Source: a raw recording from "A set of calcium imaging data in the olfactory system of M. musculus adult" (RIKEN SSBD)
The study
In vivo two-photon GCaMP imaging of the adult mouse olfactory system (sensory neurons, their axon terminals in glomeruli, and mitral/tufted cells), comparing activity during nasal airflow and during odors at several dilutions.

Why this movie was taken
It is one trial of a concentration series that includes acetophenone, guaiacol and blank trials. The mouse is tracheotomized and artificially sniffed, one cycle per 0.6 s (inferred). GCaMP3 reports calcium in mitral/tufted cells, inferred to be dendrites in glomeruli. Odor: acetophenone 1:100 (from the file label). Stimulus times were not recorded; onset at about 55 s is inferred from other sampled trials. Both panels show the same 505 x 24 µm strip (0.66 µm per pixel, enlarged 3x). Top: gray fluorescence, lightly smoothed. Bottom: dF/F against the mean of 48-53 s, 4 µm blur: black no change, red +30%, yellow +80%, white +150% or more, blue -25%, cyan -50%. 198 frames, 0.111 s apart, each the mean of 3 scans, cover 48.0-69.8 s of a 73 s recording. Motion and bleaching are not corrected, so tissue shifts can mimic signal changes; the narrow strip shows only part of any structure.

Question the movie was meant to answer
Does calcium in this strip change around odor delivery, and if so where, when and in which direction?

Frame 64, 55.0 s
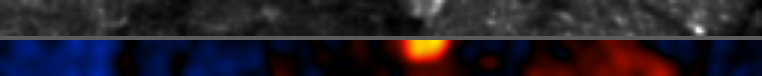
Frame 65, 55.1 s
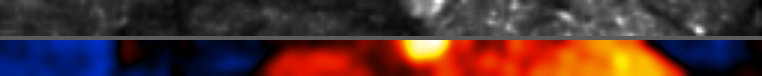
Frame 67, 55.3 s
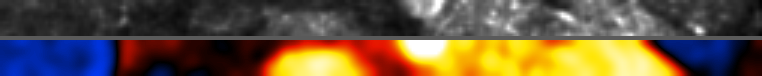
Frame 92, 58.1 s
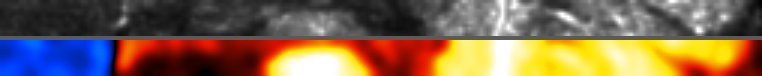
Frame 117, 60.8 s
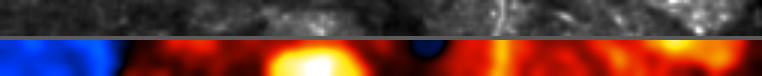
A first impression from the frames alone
The first responder shuts off first and falls below baseline while its neighbours are still driven. This roughly 20 µm structure jumps to 65-85% at 55.0 s, about one frame ahead of the tufts, and passes 150%. It fades from 56.2 s, reaches baseline near 59.5 s and is about 5% low by 60.8 s, while the adjoining glomerulus still pulses with each sniff. Its bright rim around a dimmer centre at 55.0-56.1 s fits one or more cell bodies. Notes from weaker trials report the same early lead and early fade. An early-firing tufted cell that then adapts, or is inhibited by the circuit it helped start, could explain this. A cell reporting odor onset rather than presence is a guess.

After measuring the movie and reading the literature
First-responding structure at glomerulus edge quits during odor
In one mouse, a cell-sized structure at the edge of a glomerulus (an odor-input relay) lit up slightly before everything else measured in the strip in 3 of 3 acetophenone trials, then faded to resting level within about 4-5 seconds while the neighbouring tissue was still responding to the odor.

One part of the first reader's claim does not hold. The dip below baseline during the odor (-0.13 to -0.21) matches the drift of the same patch in the blank (-0.17). A real dip comes only after odor offset, and the adjacent glomerulus dips then too. Active suppression during the odor is not shown, and the tests that could show a cause (spikes, GABA block, a volume) cannot be run on these files.

What remains is solid but small: one structure, 3 of 3 acetophenone trials, none of 2 control trials, one mouse. On the border of the large glomerulus sits a cup about 19 µm wide with a dim centre. It reaches half of its first-sniff response 93, 77 and 68 ms before that glomerulus at 1:100, 1:2700 and 1:8100. Among 32-34 soma-sized patches per trial, none is earlier and none fades as far. The margin over the fastest patch is only 22-41 ms, about one raw scan, so 'first in this strip' is fair and 'first responder' is not. Averaging three scans treats all pixels alike and cannot create the difference from tissue in the same rows; the crop could hide an earlier responder.

It then gives up. It is halved 1.6-2.0 s after onset and reaches rest after 4.4-5.0 s, while the neighbouring glomerulus stands at +0.9 to +1.8 and still follows each sniff. The glomerulus itself adapts at 1:100, so the contrast is cleanest at the two weaker doses. The resting pattern of the structure stays visible and the tissue moves by less than half a micrometre, so it did not leave the plane.

The best reading is the body of a tufted-type cell, or a synchronous pair, whose response adapts strongly. The shape, position and reported labelling fit, but the identity is inferred. The cause of the fade is untested: adapting sensory input to its own glomerulus, adaptation within the cell, and circuit inhibition all remain. Onsets within one glomerulus normally agree to tens of ms (PMC6397951), so a 70-90 ms lead over the touching glomerulus raises the possibility that the cell serves another, faster one outside the strip.

The nearest published result I opened is that juxtaglomerular cells, mostly near glomerular borders, respond at odor onset (PMC3578271). Adaptation to prolonged odor is also known. What is left as new is the pairing, in one structure, of an early lead with a near-complete shut-off, kept across an 81-fold range of dilution. The likely source paper could not be read. A taller field around this site, tracing the dendrite, would settle whether this is an onset detector or an ordinary cell of a fast, adapting glomerulus.

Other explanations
The first two are mechanisms for the fade and overlap the main explanation.
(1) The input of S's own glomerulus, possibly above the strip, adapts or its sensory neurons block (about 30% as the main cause). For: dose-dependent adapting glutamate input is known (PMC8059884); ripple of S during the fade is smallest at 1:100 (0.07 against 0.31 and 0.23). Against: time to zero hardly depends on dose. Untested.
(2) Circuit inhibition that S helps start (about 20%). No in-odor undershoot beyond the blank, so no positive evidence; not excluded.
(3) Depolarization block of the cell (about 10%). Calcium would be expected to stay raised during block (inference); it returns to rest.
(4) GABAergic juxtaglomerular cell (about 7%): possible, but large, and the labelling is reported as M/T.
(5) A small part of another fast glomerulus, not a soma (about 12%): the top is cut off. Against: soma-like cup.
(6) Focus or lateral shift (<3%): rejected by registration, resting pattern and 3 of 3 repeats.
(7) Bleaching or drift: cannot make the fade (blank drift about -0.1 to -0.2) but accounts for most or all of the in-odor undershoot.
(8) Averaging and cropping: each frame averages 3 scans, the same for all pixels. Row timing within a scan (up to about 36 ms, direction unknown) could shift the lead over lower rows but not over same-row G1 tissue (S +1.16, G1 top rows +0.01 at the onset frame). The crop can hide an earlier responder and the true shape.

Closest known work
Nearest: PMC3578271 (opened, passages): in vivo juxtaglomerular cells, mostly odor-onset (ON) responses, ~80% within 20 µm of the glomerular border. Same: onset response of border cells. Left as new: the same structure both leads the strip and shuts off while adjoining tufts stay driven, over an 81-fold dilution range.
PMC5719977 (opened): mitral cells adapt to continuous odor, 71% of responses, stronger ones more; mean decay about 9 s. Differs: mitral cells, slower, no onset order.
PMC8059884 (opened): glutamate input adapts across 2 Hz inhalations, more at high concentration, with matching M/T calcium. Differs: glomerular signals.
PMC6597857 (opened): artificial inhalation; sister tufted cells differ; CCK+ superficial tufted cells brief. Differs: single inhalations at 0.25 Hz.
PMC5890244 (opened, passages): sister M/T cells of M72 respond diversely; only the strongest ligand gives stereotyped early excitation across concentrations.
PMC4672005 (opened): M/T responses shrink and are delayed by the seventh sniff.
PMC6397952 (opened): some M/T cells signal concentration change.
PMC6397951 (opened): onset latencies span about 150 ms across glomeruli, tens of ms within one.
PMC7198493 (opened): depolarization silencing, mainly in OMP-knockout sensory neurons.
PMC3610170 (opened): M/T population dynamics in glomeruli; no matching cell found in the passages.

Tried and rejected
In-odor undershoot: equal to the blank, slightly below guaiacol, so not established. Lead as a noise or threshold effect: rejected by patch ranking with noise resampling, but the margin over the fastest patch is about one raw scan. Focus loss and motion: rejected. One shift estimate for the far-right field in one trial was absurd (-14.75, 84.25 px), a failed registration, and was ignored. Slow indicator decay alone: unlikely, since decline starts mid-odor and is slower at first than the 0.2-0.6 s offset decay of the glomeruli; the stop time of spiking is not recoverable. Two cells: not excluded. Dendrite into G1: not proven. Unique fader: not at 1:100. Isolated G1 pixels at 1:2700 have mapped onsets before S (frame 62), not seen in patch averages. Odor-trial baseline scatter in a check includes odor onset and was not used. An extra movie was not available. Source paper not found.

